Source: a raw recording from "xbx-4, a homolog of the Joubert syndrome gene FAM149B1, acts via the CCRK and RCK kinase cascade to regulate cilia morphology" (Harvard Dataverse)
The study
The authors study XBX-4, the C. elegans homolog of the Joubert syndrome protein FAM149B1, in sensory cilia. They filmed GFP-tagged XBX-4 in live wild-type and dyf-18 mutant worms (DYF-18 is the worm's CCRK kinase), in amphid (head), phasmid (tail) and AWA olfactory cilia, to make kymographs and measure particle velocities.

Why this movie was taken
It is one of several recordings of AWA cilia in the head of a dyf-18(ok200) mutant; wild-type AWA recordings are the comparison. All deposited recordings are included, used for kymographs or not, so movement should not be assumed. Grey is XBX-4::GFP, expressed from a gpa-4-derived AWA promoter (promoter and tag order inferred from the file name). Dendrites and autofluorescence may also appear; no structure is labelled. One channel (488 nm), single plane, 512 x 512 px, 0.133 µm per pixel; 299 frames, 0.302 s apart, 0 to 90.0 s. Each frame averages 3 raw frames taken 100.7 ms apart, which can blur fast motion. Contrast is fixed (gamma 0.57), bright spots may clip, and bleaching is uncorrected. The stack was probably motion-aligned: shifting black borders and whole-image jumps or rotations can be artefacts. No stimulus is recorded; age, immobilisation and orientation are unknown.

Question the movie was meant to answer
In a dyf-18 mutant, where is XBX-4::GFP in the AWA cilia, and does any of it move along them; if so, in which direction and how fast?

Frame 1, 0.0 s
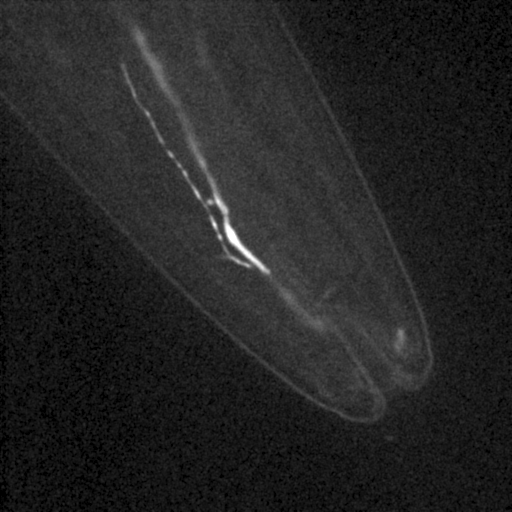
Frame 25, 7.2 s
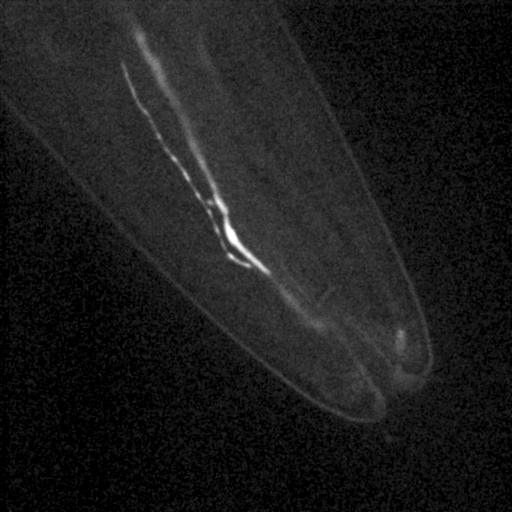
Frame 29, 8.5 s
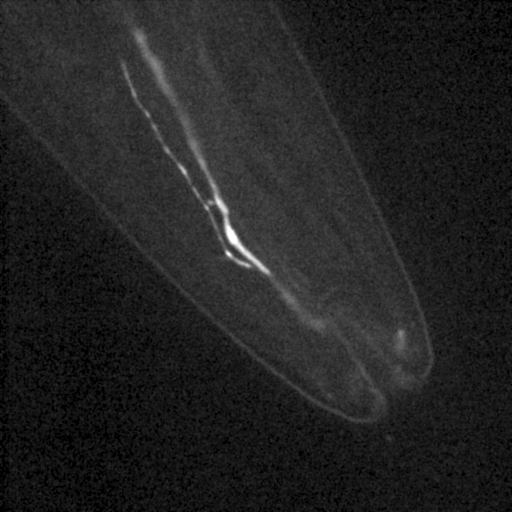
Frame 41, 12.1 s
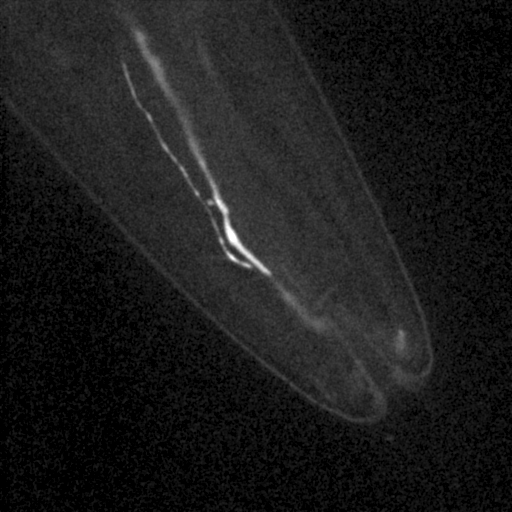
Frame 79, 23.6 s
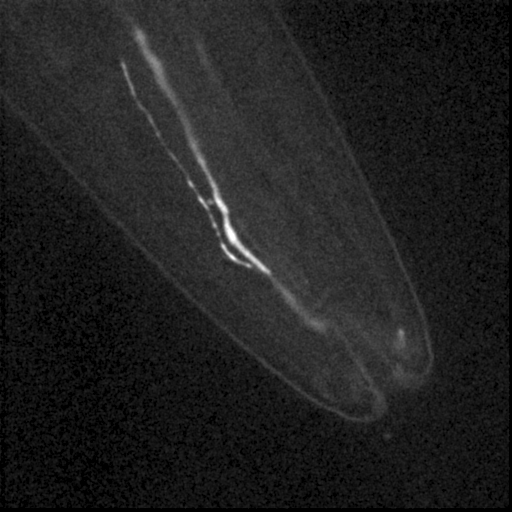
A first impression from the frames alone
XBX-4 trains turn around at one fixed place well before the visible end of the process. Seen: trains slow, stop or reverse near the same place at about 14, 18.5, 26.5, 32.5, 37.5 and 50 s, and a load slows there again at about 90 s, after the head had tilted and returned. The last few micrometres carry steady signal with no train visibly entering and no build-up. A site that recurs after refocusing is more likely anatomical than a focus effect. Inference: the axoneme, or the part of it trains can use, may end before the membrane does, leaving a segment filled by diffusion or static XBX-4. DYF-18 acts in a pathway known to set axoneme length and stability, so a mismatch between axoneme and membrane length would be informative.

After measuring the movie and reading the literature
Cilium transport turns back before the glowing end
In the one mutant smell-neuron cilium that could be followed, none of nine tracked packets of a cilium protein was seen to travel through the last five micrometres, which glow steadily; they stopped or turned back five to eight micrometres before the visible end, for an unknown reason.

First, the limits. This is one cilium in one animal. None of five other movies opened could test it: one dyf-18 movie has clear trains but its process fades before an end, and neither wild-type movie shows trains on the path tried. There is no microtubule or membrane marker and no photobleaching. So the cause, and any role of DYF-18, are untested.

What is seen: in this AWA cilium a long process bends back towards the tail, and XBX-4::GFP moves along it in trains. They leave the junction at about 0.75 µm/s, speed up to about 1.1 µm/s and return at about 2.6 µm/s. This makes it likely, not proven, that outward is anterograde IFT.

Nine of nine automatically tracked trains reach their farthest point at 24.3-27.7 µm, while the visible process continues to about 32 µm; about five have a clear return track by eye and the rest stop or fade. It is a zone, not the single fixed place first reported. Trains were again seen slowing there after the head tilted.

The last 5 µm carry steady signal. Motion there has no outward bias, and planted trains weaker than those reaching the zone are detected, though very faint ones are not. Against a perfectly quiet end: 1-4.5% of pixels at 30-32 µm pass the threshold, the threshold was set inside the segment, and one inward line fit at 71.6 s is unexplained. Frame averaging could hide fast faint particles. It cannot create the turns.

The segment is in focus and begins at a sharp step at 27.3-27.4 µm, just past a dim gap, in six of six time windows. Whether material builds up is undecided: the extreme tip brightens, but focus drifts.

The favoured reading is that usable microtubules end around 24-28 µm while membrane and resident XBX-4 continue. Most turns lie 1.5-3 µm before the step, and the gap is unexplained; both count against its simplest form. The main rival is a pinched or separate piece. Next comes turning before the end of an intact track, since single IFT dyneins in worms turn anywhere.

The nearest paper opened is the electron microscopy of wild-type AWA cilia, where some branches lack discernible microtubules; such an end need not be a mutant effect. Chlamydomonas trains turn and split at the tip itself. The record does not mention this, and the source paper could not be opened. What is left as new is live trains turning 5-8 µm short of a visible, XBX-4-filled end, in one cilium.

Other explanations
1) The static piece is a constricted, pinched-off or separate process. For: dim gap and sharp step in 6 of 6 windows, beaded signal beyond; neurite-tip abscission is reported in worm neurons with hyperactive OSM-3 (PMC11217292). In a single plane an abutting process could look collinear. Against: the gap is not dark, the piece shifts with the process by about 0.1 µm, and the 49.5 s train overlaps its edge. About 25%.
2) Track continues, but trains turn or disassemble before its end. For: turns are spread over 3.3 µm; single IFT dynein turns anywhere (PMC5331336). Against: those switches have no hotspot, whereas here whole trains turn in one distal zone. About 18%.
3) Faint or single-particle entry below detection. Injection misses amplitude 2 and barely shows 4, and the 71.6 s inward fit is unexplained. About 10% as main explanation.
4) Focus, alignment or bleaching artefact. Against: sharp end, step constant to about 0.15 µm. About 2%.

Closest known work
Nearest: PMC3965213 (Doroquez 2014, passages opened): in wild-type AWA cilia microtubules segregate unevenly and some branches have none discernible; how transport occurs there is left open. Same: AWA ciliary membrane apparently without track. Differs: EM, wild type, whole branches, no live transport. Left as new: live trains turning 5-8 µm short of a visible XBX-4-filled end, in one cilium.
PMC5662288 (Chien 2017, passages opened): Chlamydomonas trains turn almost only at the tip, split into about 2.4 retrograde trains and return faster. Differs: at the tip itself.
PMC5331336 (passages opened): worm IFT dynein turns at any location. Differs: single molecules, no shared zone.
PMC9391949 (passages opened): dyf-18(ok200) AWA morphology; cites Maurya 2019 for longer cilia and microtubule stability. No turnaround. Maurya 2019 was not found or read.
PMC11217292 (passages opened): tip abscission with hyperactive OSM-3; dyf-5 mutations suppress the ciliary defect. A lead for the gap only.
PMC11412320 (passages opened): vertebrate CCRK-MAK/ICK regulate tip turnaround; in the passages read, no trains turning before a visible end.
PMC11593760 (passages opened): AWA IFT and periciliary branches; in the passages read, no turnaround zone.

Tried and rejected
Focus as cause of the boundary: rejected (widths). Mis-aligned frames 252-261 were left out of the power, detection and time-window tests. A single turning point: rejected, 3.3 µm zone. Larger trains going farther: suggested by eye, not significant in nine trains (Spearman 0.33, p=0.39; 0.46, p=0.21 when scaled to background). Local inward speed scores gave band-edge values and were replaced by line fits. Reversed polarity (base at the far end): disfavoured by outward acceleration and splitting on return, not excluded by a base marker. Accumulation at the tip: left open. Averaging of 3 raw frames: outward trains move about 0.3 µm per frame, below the process width, so it cannot create the turns; at 2.6 µm/s it smears about 0.8 µm, so fast faint particles in the end segment could be lost. Clipping: not the cause of steadiness, mean linearised values in the segment are about 35-55 of 255. Single plane: a process just above or below could mimic a continuous end.

